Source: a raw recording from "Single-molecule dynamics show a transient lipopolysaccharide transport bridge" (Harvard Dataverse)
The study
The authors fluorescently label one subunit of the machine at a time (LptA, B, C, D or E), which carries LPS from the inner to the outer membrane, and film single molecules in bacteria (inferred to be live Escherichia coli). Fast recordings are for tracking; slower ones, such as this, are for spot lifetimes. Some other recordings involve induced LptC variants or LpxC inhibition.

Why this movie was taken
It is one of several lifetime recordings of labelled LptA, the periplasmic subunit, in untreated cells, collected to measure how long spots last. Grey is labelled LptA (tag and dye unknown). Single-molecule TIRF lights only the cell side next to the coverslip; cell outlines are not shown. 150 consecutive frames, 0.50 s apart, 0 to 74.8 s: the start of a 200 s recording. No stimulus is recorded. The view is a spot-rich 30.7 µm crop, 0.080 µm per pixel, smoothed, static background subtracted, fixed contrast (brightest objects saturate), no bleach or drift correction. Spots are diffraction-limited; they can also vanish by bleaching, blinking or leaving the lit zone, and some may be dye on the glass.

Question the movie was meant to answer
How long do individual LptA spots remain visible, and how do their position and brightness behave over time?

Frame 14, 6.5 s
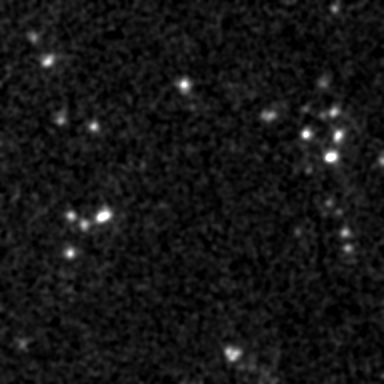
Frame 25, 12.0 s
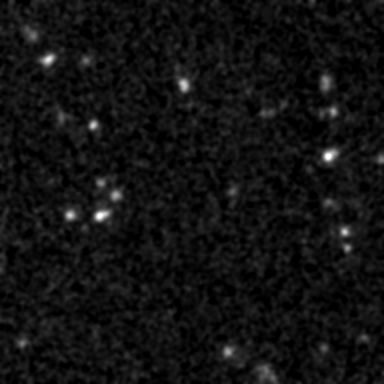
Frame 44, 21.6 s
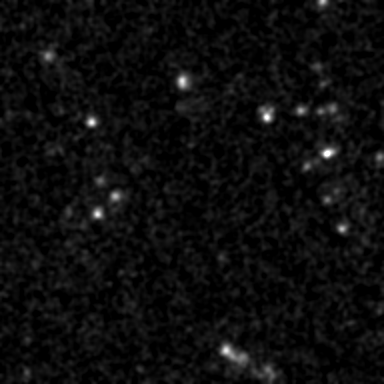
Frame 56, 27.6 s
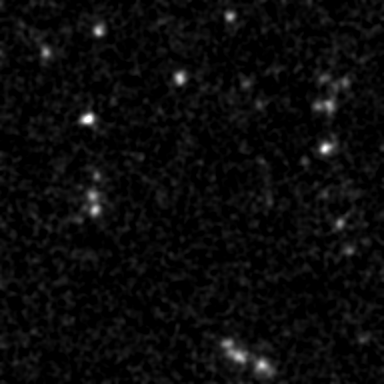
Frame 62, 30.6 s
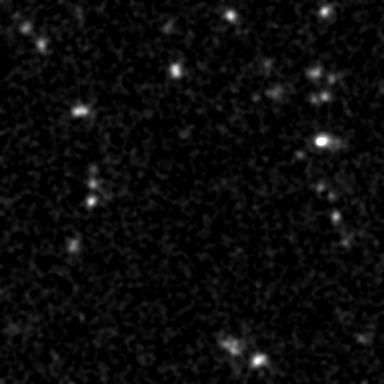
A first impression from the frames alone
A faint, flickering LptA site lasts about 50 s, is at times joined to its bright neighbour by a streak, then steps up just after the neighbour dims. The frames show dim LptA at the same place relative to the bright spot in many frames (e.g. 2.0, 6.5, 10.5, 14.6, 21.6, 25.6, 30.6, 36.6 s), well before the bright arrival at 49.7 s. At 17.1 s, and more weakly at 21.6 and 42.7 s, a thin line of signal runs between the two sites, and at 40.2 s a curved patch lies between them. The bright site dims at 47.2-48.2 s, the faint site is smeared at 48.7 s, and by 51.2 s the two are similarly bright. The faint site shares the cells' ~2 µm shift, so it is not dye on glass. Inference: this may be an existing docking site that LptA visits for less than one exposure, giving sub-unit brightness, until a molecule is held longer. The streaks could be molecules moving between the two sites. This adds to the notes, which treat 49.7 s as a fresh arrival. A dimmer molecule deeper in the evanescent field, or bleaching followed by an unrelated docking, would also fit.

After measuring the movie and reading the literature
Faint LptA spot ends; brighter one appears nearby
In one event, a faint spot of a labelled bacterial transport protein stayed at one place for about 46 seconds and was lost there, and a brighter spot appeared within seconds about 0.4 micrometres away, so the faint place itself did not brighten, although one molecule moving between the two places cannot be excluded.

Against my own reading first: I took the loss of the faint spot and the nearby arrival as unrelated. The test this needs came out partly against it. Across four LptA movies, 14 of 160 arrivals follow, within 1-6 frames, a loss 0.3-0.6 um away; 7.3 are expected from time-shifted data (sd 2.5). Same-frame pairs are 6 against 1.1. LptB shows more (11 of 60 against 3.1); LptC does not (15 of 86 against 13.1). Side lobes of the spot filter may add to this, but a link between the two spots cannot be dismissed. Tests with two colours or short exposures cannot be run here.

What is seen is one event. A faint LptA spot, F, sits 1.98 um from a bright one through frames 1-93. It is lost from its place at frames 94-96, before the bright spot dims at 96-97, returns at 97-98 and is gone at 99. A brighter spot, N, is complete at frame 100, 0.42 um from F. In single frames, 0 of 23 F positions pass the midpoint and 0 of 23 N positions fall short of it. With the bright spots masked, the field moves only 0.26 px, against 5.2 px between F and N. Nothing stands at N earlier and nothing remains at F later, where an injected copy is recovered. So the claim that the faint site itself stepped up fails. Either another molecule arrived (about 60%) or F's molecule moved and brightened (about 25%).

F is close to a steady level, with frame-to-frame scatter 16.6 against 14.2 for one comparable spot, but slightly more slow variation (total sd 20 against 15) and a few dips. This does not look like repeated brief docking, though very fast visits would average to a level. The traces do not anticorrelate.

The line between F and the bright spot carries a real standing excess, the largest of 36 directions; transient streaks number 2 of 89 frames, within the range of other directions. The frame-81 patch is real but off the line.

Processing matters. Smoothing, twofold enlargement and saturation broaden spots and can bridge close ones; averaging could have hidden a shift, which is why single frames were fitted. The 75 s spot-rich crop cannot bound how often such events occur. Drift made two places 0.4 um apart look like one on stills, and shared drift does not exclude dye on glass.

The nearest paper opened (PMC5147803) reports confined, blinking single envelope proteins. The source paper could not be read. Nothing new is established; molecule identity and cause remain untested.

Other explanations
1. Same molecule moves 0.42 um and brightens about 3.3 times: about 25%. For: frame 98-99 handover, broad frame-98 signal (sigma 5.0 px), weak displaced patch at 94-96, excess of nearby loss-arrival pairs. Against: needs a lasting brightness rise as well as a move.
2. Molecule released from B at 96-97 is caught at N: about 10%. For: order, smeared 98-99. Against: N (252) is over twice B's loss (about 105, limited by B's saturation); pairs at about 2 um are 22 of 155 vs 16 expected.
3. Reader's reading, brief docking at one site then a long hold there: about 3%. For: small slow variation in F. Against: the hold is 0.42 um away; F present through frames 1-93.
4. F deeper in the evanescent field, as a reason for its dimness: compatible with the best explanation and with rival 1. F is narrow (sigma 2.9 vs 3.5 px for N), so no sign of defocus.
5. Streaks as traffic between B and F: not needed; a weak standing source or B's elongation plus passing molecules fits, though the standing excess is not itself identified.

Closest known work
Nearest paper opened: PMC5147803 (passages), single-molecule tracking of TonB and FepA in live E. coli. Same: single envelope proteins, confined, selected by single-step bleaching or blinking. Differs: other proteins, and no dim spot followed by a bright one nearby in the passages read. Left as new: nothing established. PMC10842706 (source; tried, not readable): its title reports a transient bridge. PMC12738788 (opened) and PMC13742822 (only a short record): Lpt structures in Pseudomonas, nothing matching in what was searched. PMC8727689 (abstract only): Lpt complex stability, no imaging in the abstract.

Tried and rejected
My first account called the two events independent at about 80%; checks ran the missing short-range test and it went against that, so the probability was lowered. Reflection-subtracted mid-site amplitude: B is asymmetric and N's wings leak in. Constant-baseline streak count: mixes the standing shoulder with transients. Free fits of four spots for separate drift: poor starts. Loose loss-arrival count: accepts filter side lobes as losses; replaced by a check, where lobes may still contribute. Long-range pair detector missed B's own dimming because B saturates. First tracking script failed. Searches found no matching event.

